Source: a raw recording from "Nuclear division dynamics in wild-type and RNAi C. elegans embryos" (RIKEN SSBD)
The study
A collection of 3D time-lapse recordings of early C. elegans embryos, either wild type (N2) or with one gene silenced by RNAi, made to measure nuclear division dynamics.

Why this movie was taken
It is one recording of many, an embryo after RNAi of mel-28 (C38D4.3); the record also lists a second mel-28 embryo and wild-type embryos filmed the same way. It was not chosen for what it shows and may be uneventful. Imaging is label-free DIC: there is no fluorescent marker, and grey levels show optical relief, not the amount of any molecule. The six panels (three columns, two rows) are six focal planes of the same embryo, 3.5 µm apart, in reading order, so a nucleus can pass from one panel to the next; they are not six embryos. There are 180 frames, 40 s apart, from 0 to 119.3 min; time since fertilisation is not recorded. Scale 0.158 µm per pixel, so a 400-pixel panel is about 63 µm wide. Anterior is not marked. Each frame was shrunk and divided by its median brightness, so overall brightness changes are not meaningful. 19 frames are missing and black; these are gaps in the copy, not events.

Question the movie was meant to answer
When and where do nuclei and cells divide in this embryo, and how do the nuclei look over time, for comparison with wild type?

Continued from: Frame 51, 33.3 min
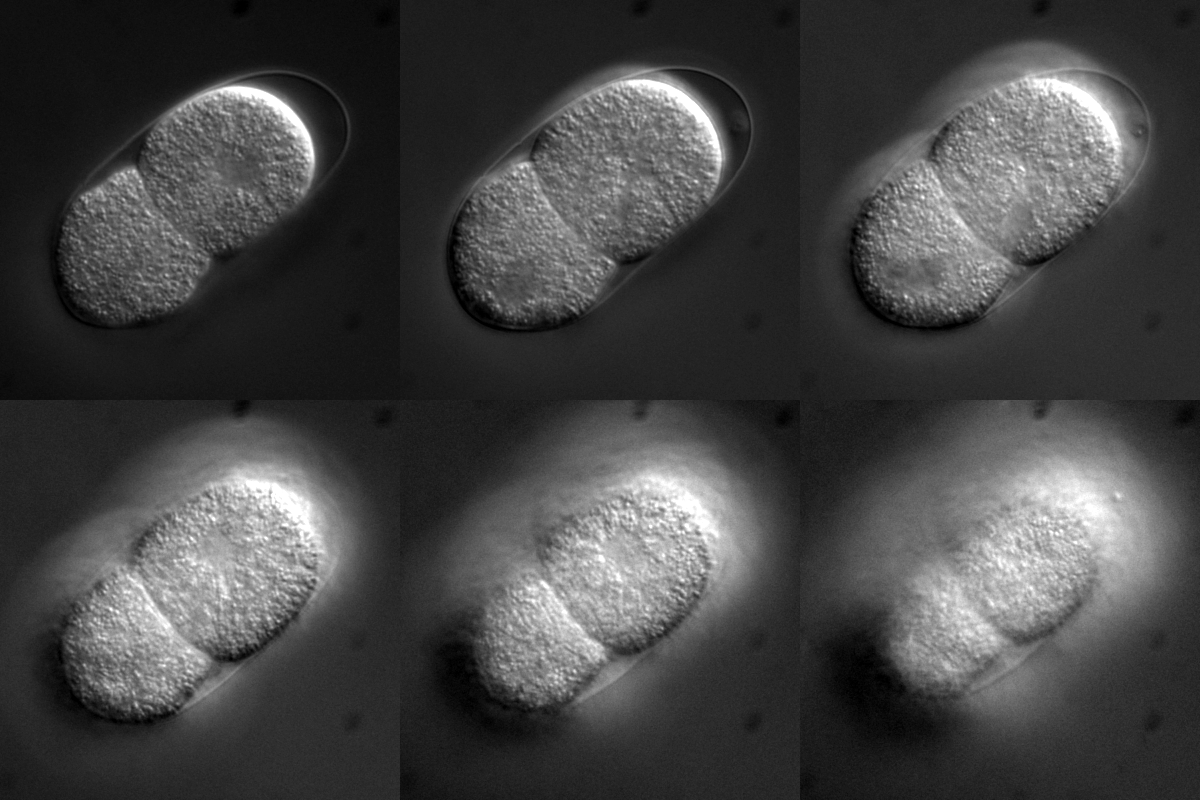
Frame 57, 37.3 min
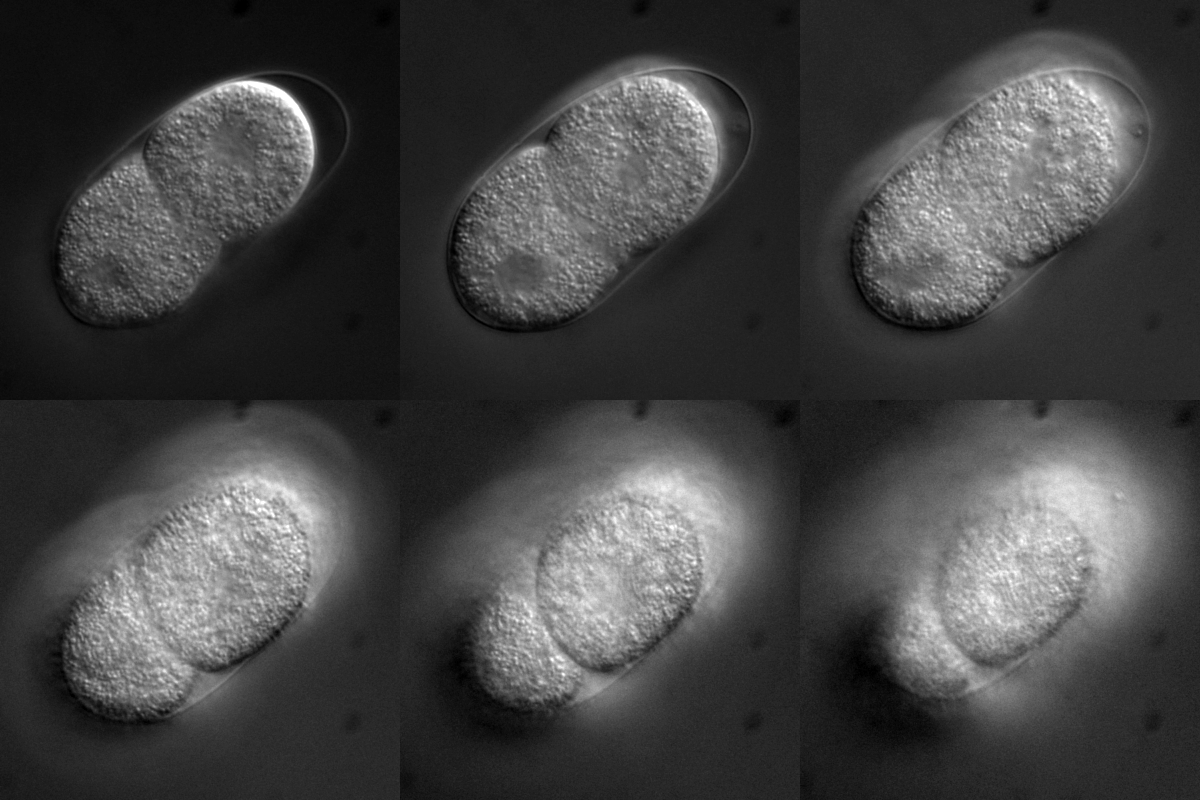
AB is probably in anaphase, with a spindle running through the depth of the embryo, and its elongation is tilting the contact with P1. Between 36.7 and 37.3 min, AB's lower part advanced roughly 4 µm over P1, whose profile there shrank, while its upper part moved less than 1 µm the other way and P1 broadened beside it. The boundary blurs in the intermediate planes because the two cells now overlap obliquely, not because they have fused.

AB has a granule-poor area in the upper planes, clear by 36.7 min, and fainter paler areas with roughly radial granules deeper down. These would fit two centrosomal asters, favouring the tilted spindle suggested earlier. In wild type, AB elongation likewise skews the cells within the shell, but passive slippage could contribute here.

No AB furrow is yet clear. P1's clearing has become a single compact disc in the upper planes, probably its interphase nucleus. It took about 14 min after cytokinesis to stand out this well, whereas wild-type nuclei filmed the same way are plain within about 3 to 6 min, so nuclear assembly looks slow rather than absent. AB appears ahead of P1, as in wild type.

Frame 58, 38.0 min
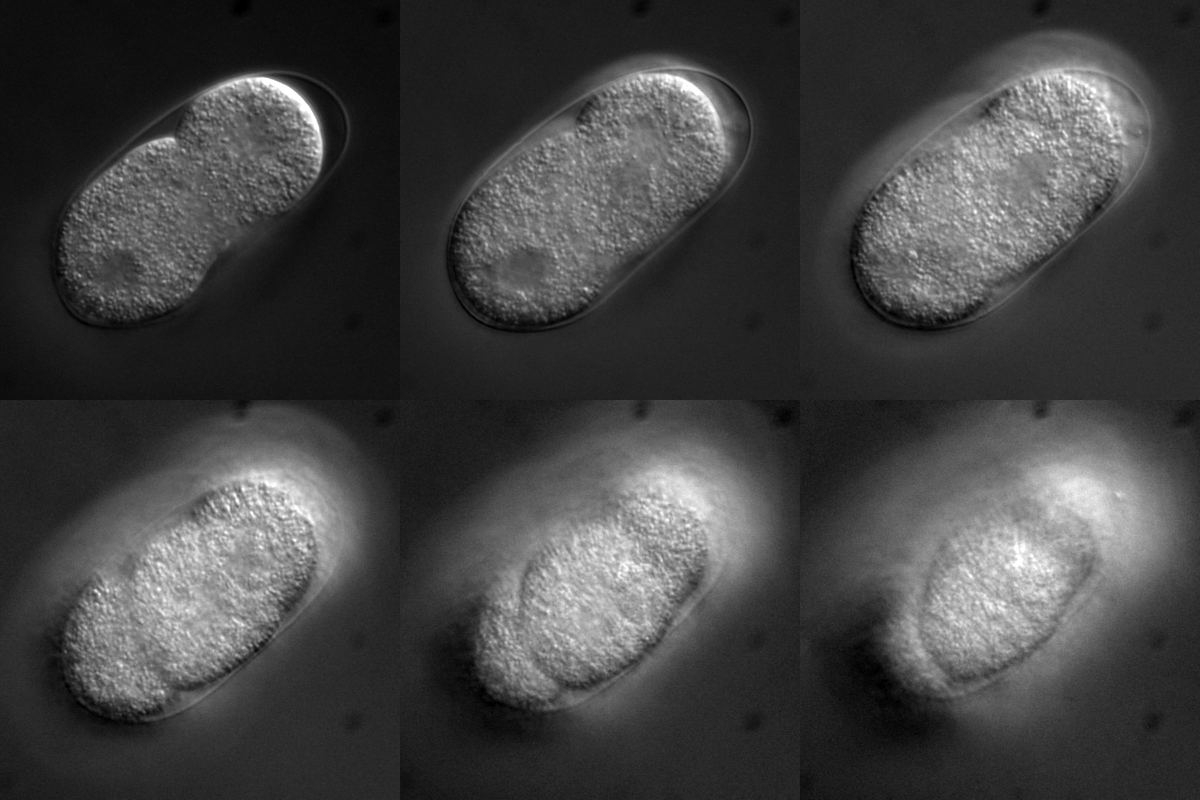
AB's elongating spindle is probably skewing the cell strongly, with its upper part moving anteriorly and its lower part sliding over P1. In the upper planes the notch between the cells moved about 4 to 6 µm toward the anterior in 40 s. In the deepest planes AB advanced another 4 µm toward the posterior and covered more of P1. These opposite shifts at different depths favour active anaphase elongation within a confining shell over simple slippage.

A new dent on one AB flank in the lower planes, with a lobe beyond it toward the anterior, is probably AB's cytokinetic furrow beginning between future ABa and ABp. It is still partial, and granular cytoplasm continues past it, so cortical buckling from the shape change is possible. A compact clearing in AB at mid-depth could be a centrosomal area or a re-forming nucleus.

P1 keeps a distinct, rounded disc about 7 µm across, probably its interphase nucleus, against about 9 µm for wild-type P1 at this stage. It shows no furrow, so P1 still lags AB. Chromosome segregation cannot be judged.

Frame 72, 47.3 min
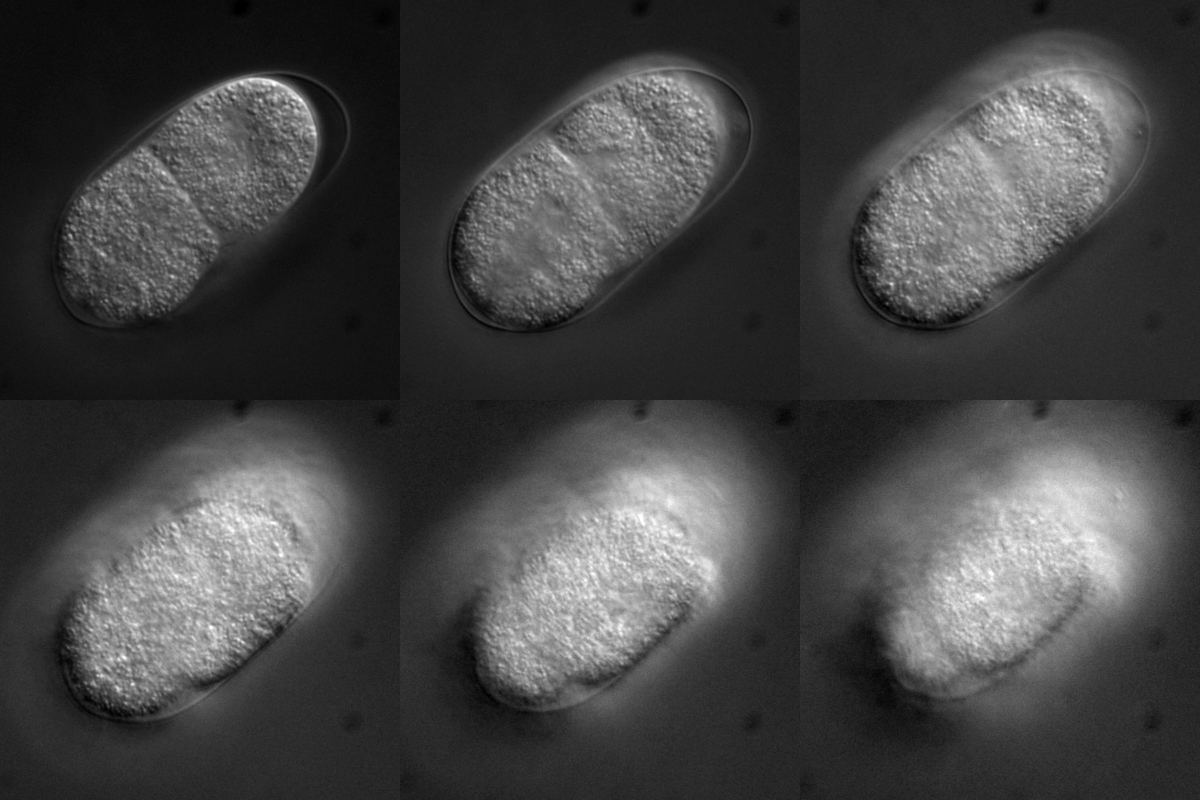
AB has probably completed cytokinesis, making a three-cell embryo, while P1 remains undivided. By 39.3 min the dent noted earlier had become a deep furrow. ABa now lay in the upper planes and toward the anterior, and ABp deeper, between ABa and P1, so the furrow was real and the spindle tilted. From about 42 to 46 min the notches filled as the cells flattened against each other, as in wild type after division. The ABa–ABp contact is now hard to trace at depth. Cleavage furrows do regress in some mel-28 mutant embryos (PMC4920428), so late regression is not excluded.

P1's nucleus, a disc about 8 µm across at 39.3 min, moved roughly 5 µm from the posterior pole toward the cell centre by about 42 min. It stayed clear until about 45 min, then gave way to a diffuse streak along the long axis, as expected when a nucleus–centrosome complex becomes a spindle. P1 has no furrow 8 to 9 min after AB's began, whereas in controls it lags by about 2.5 min (PMC4920428). A checkpoint response to damaged or poorly segregated chromosomes could explain this delay, but DIC cannot test that.

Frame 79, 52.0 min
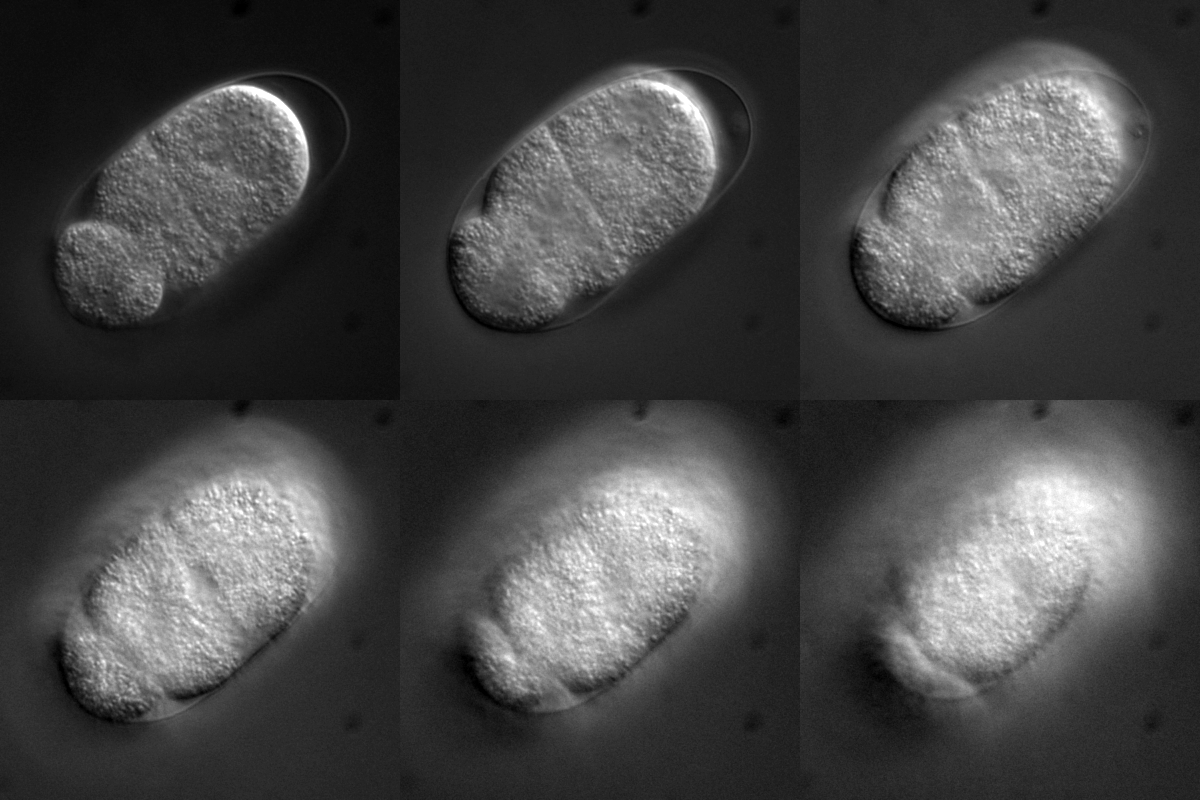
P1 has entered cytokinesis, pinching off a small posterior cell, presumably P2, from the future EMS. At 49.3 min its flanks were still smooth around a granule-poor central band, likely the spindle region. By 51.3 min furrows cut in from both sides, so most ingression took at most 2 min. At 52.0 min P2 is a rounded lobe roughly 17 µm across, well outlined in the uppermost and deeper planes, but granular cytoplasm still joins the halves in between, so closure is incomplete. The furrow's posterior position fits an asymmetric P-lineage division, with PAR polarity preserved, and supports the axis assignment.

P1's furrow trails AB's by roughly 11 to 13 min, far beyond the usual 2 min. In other work, replication stress or DNA damage delays P1 preferentially through ATL-1/CHK-1; poor nuclear import could also slow mitotic entry. DIC cannot separate these.

Granule-poor areas lie in both forming daughters, probably centrosomal; no crisp nucleus is visible.

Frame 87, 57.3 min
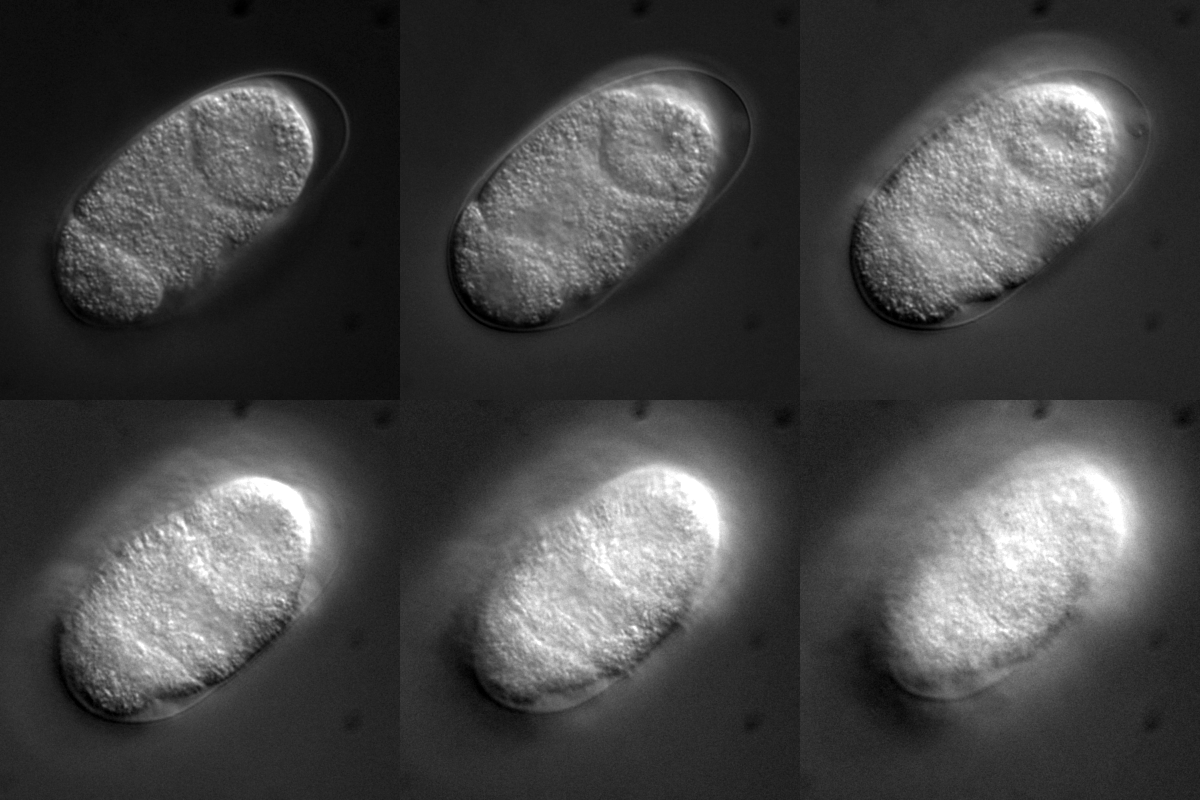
P1 has probably completed cytokinesis, so the embryo now appears to have four cells. At 54.0 to 55.3 min a boundary separates P2 from EMS in the upper planes and, as a line, deeper down. By 57.3 min their flanking notches are shallower, fitting cells flattening against each other after division. In the deeper planes P2, ABp and ABa lie in series with two contacts between them, so AB's earlier cytokinesis held and did not regress.

ABa is probably entering or passing through its next mitosis. Between 52.7 and 54.0 min it rounded up at the anterior end, with a sharp outline and a second contact running to the flank, probably ABp's border. Mitotic cells stiffen their actomyosin cortex and loosen contacts. This rounding comes about 15 min after AB's furrow, by which time wild-type ABa and ABp filmed the same way have already furrowed (about 13 min), so the AB lineage is also running slowly.

By 57.3 min ABa's upper profile is smaller and rounder, about 17 to 19 µm across, while cytoplasm reaches further anteriorly in the deeper planes. ABa may be elongating or dividing through the depth, or a neighbour may be sliding beneath it. Its pale centre lacks a crisp nuclear edge.

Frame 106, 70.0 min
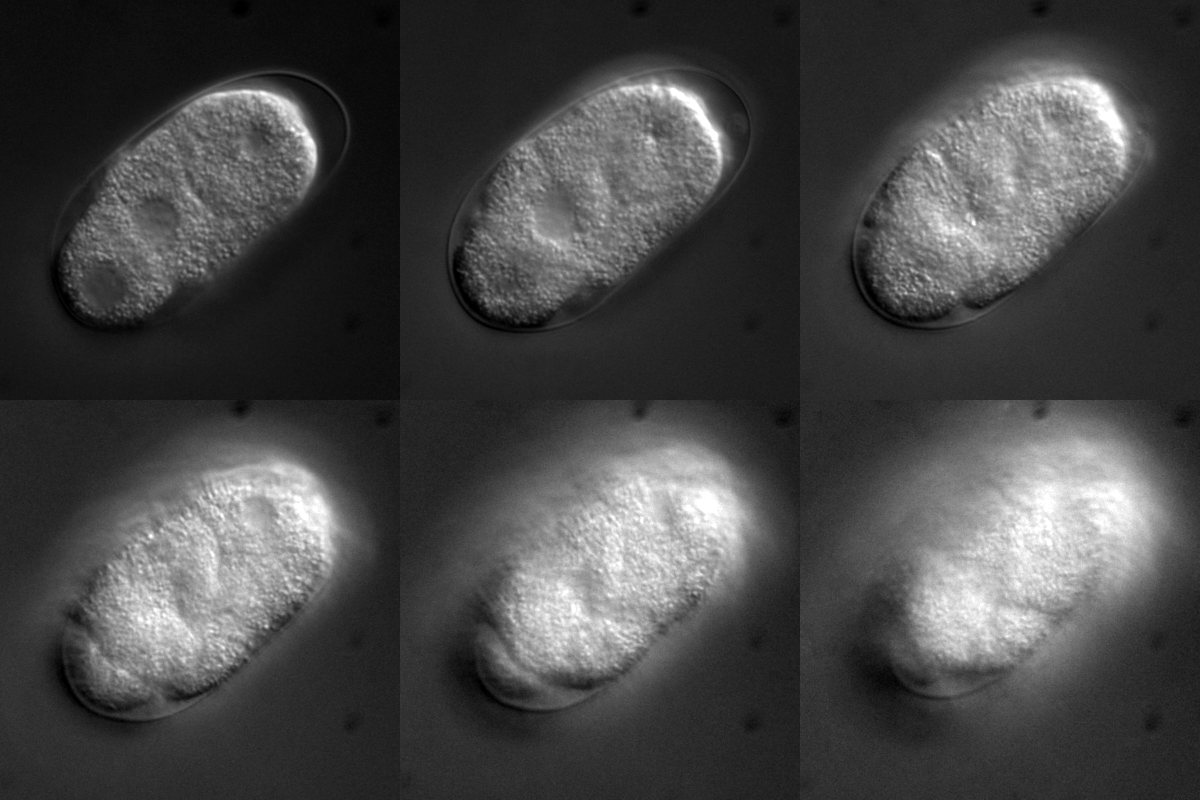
ABa has probably divided, and ABp with it. Notches cut into the anterior surface in the deeper planes at 58.7 to 59.3 min and reached the upper planes by 61.3 to 62.0 min. A cleft also opened in the deepest planes at 58.7 min, and by 60.0 to 60.7 min three contacts met there in a Y, as expected if a second AB daughter split at the same time. The surface was nearly smooth by 66.0 min, as daughters flattening together would produce, although closure cannot be followed. These furrows trail AB's by about 21 min, against about 13 min in wild type, so AB-lineage cycling is slow.

EMS and P2 have each developed a compact granule-poor disc, faint at 60.7 to 61.3 min, clear by about 64 min and now about 6 to 8 µm across. Their persistence and single, rounded form favour interphase nuclei over centrosomes, though their edges remain soft. Like P1's disc, they needed over 10 min after cytokinesis to stand out. MEL-28 depletion therefore seems to slow and impair nuclear assembly rather than abolish it, perhaps through residual protein; fixed mel-28 embryos likewise show a few larger nuclei with irregular envelopes (PMC4920428). An anterior cell shows a smaller clearing.

By 70.0 min, a new cleft near the posterior end at depth suggests EMS or P2 is rounding or shifting, possibly before mitosis; neither has clearly furrowed.

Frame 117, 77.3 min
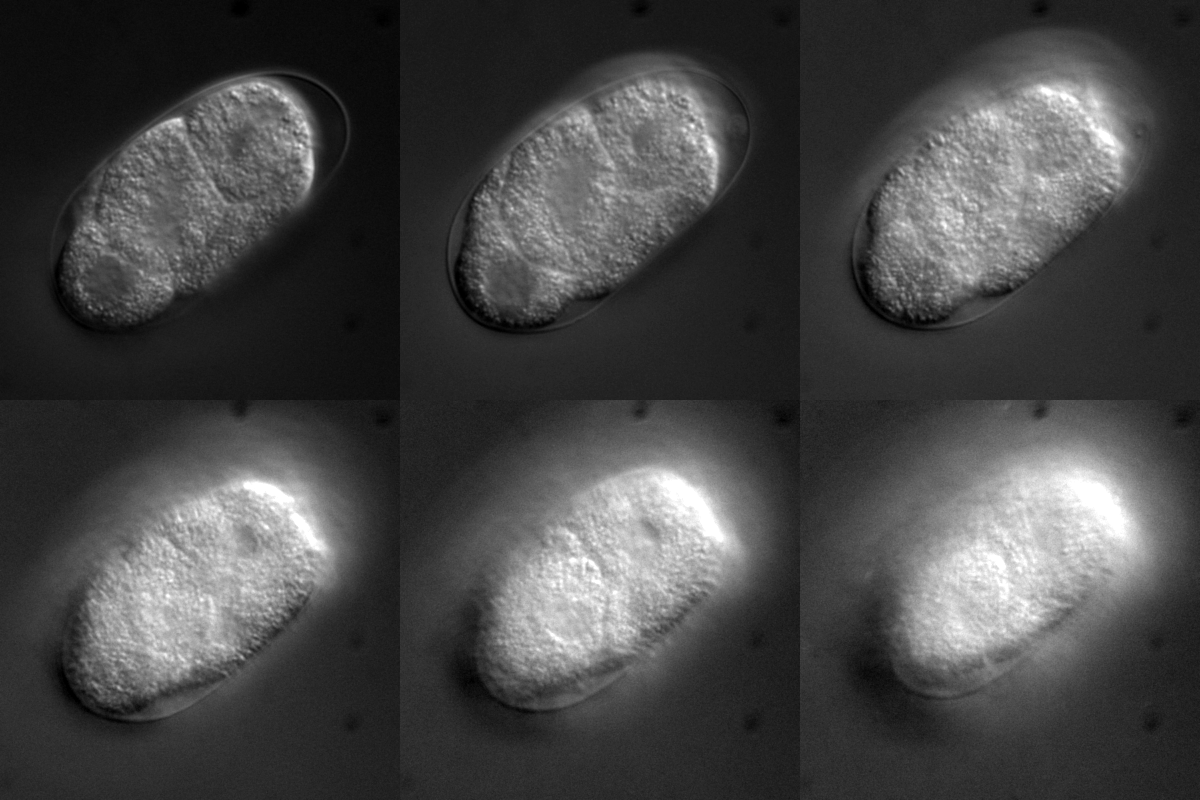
EMS is probably entering mitosis ahead of P2, preserving the wild-type order. Its nucleus remains a rounded disc, roughly 8 µm across, through 73.3 min. It then loses its outline by 74.6 min and gives way to an elongated, diffuse granule-poor area by 77.3 min, as expected if the envelope breaks down and a spindle assembles. P2 instead keeps a compact disc, so it is probably still in interphase or prophase. This difference between neighbours supports calling both discs nuclei, but doesn't show how intact their envelopes are. EMS has not furrowed, more than 20 min after P1's furrow.

Contacts sharpen between EMS and P2 and around an anterior cell, probably an ABa daughter, while a rounded outline appears at depth beneath EMS. Cortical stiffening before mitosis could explain this, although the deep cell may be EMS itself or an ABp descendant. The posterior cleft seen at 70.0 min filled in by about 74.6 min, so it was a shape change rather than a furrow.

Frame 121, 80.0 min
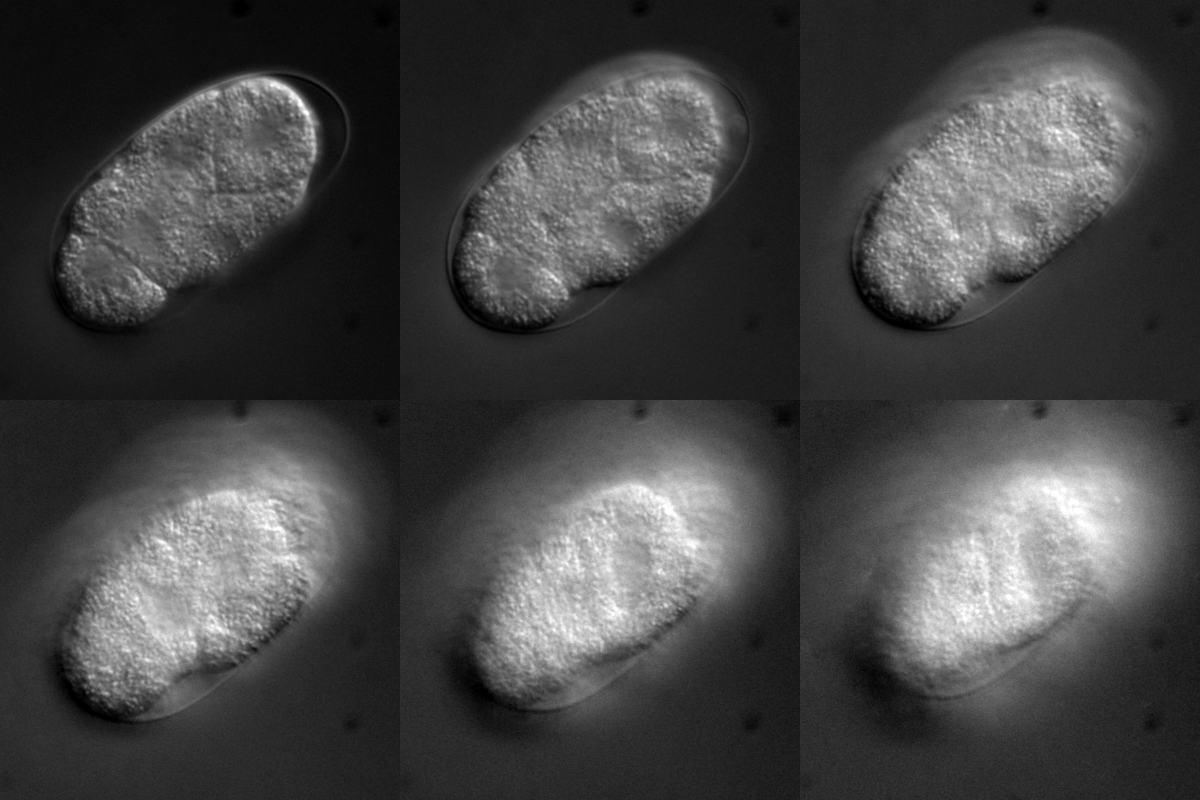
EMS is probably in anaphase or telophase, while P2 is now entering mitosis a few minutes behind it. EMS's elongated clearing at 77.3 min gives way to separate granule-poor areas. From about 78.7 min one lies in the uppermost plane, toward P2, and by 80.0 min another lies 7 to 10 µm deeper, with granular cytoplasm between them. They fit the two poles, or re-forming nuclei, of a spindle tilted through depth. In wild type, P2 signalling rotates EMS's spindle onto the long axis, so this tilt hints at incomplete alignment, though a neighbour's nucleus could account for the deeper clearing. EMS has no convincing furrow yet. A compact disc that appears near the opposite flank by 80.0 min lies in a separately outlined cell and is probably that neighbour's nucleus.

P2's nuclear disc loses its outline and becomes diffuse as P2 rounds, sharpening its contact and deepening its flank notch, consistent with envelope breakdown and cortical stiffening.

AB descendants also reshape. An anterior notch appears at 78.6 min and cuts deeper through several planes by 79.3 min, leaving an anterior lobe, while the deep round outline disappears and a broader clearing forms anteriorly. This looks like an AB descendant's furrow, about 20 min after the last AB-lineage round, but sliding is possible and closure is not established.

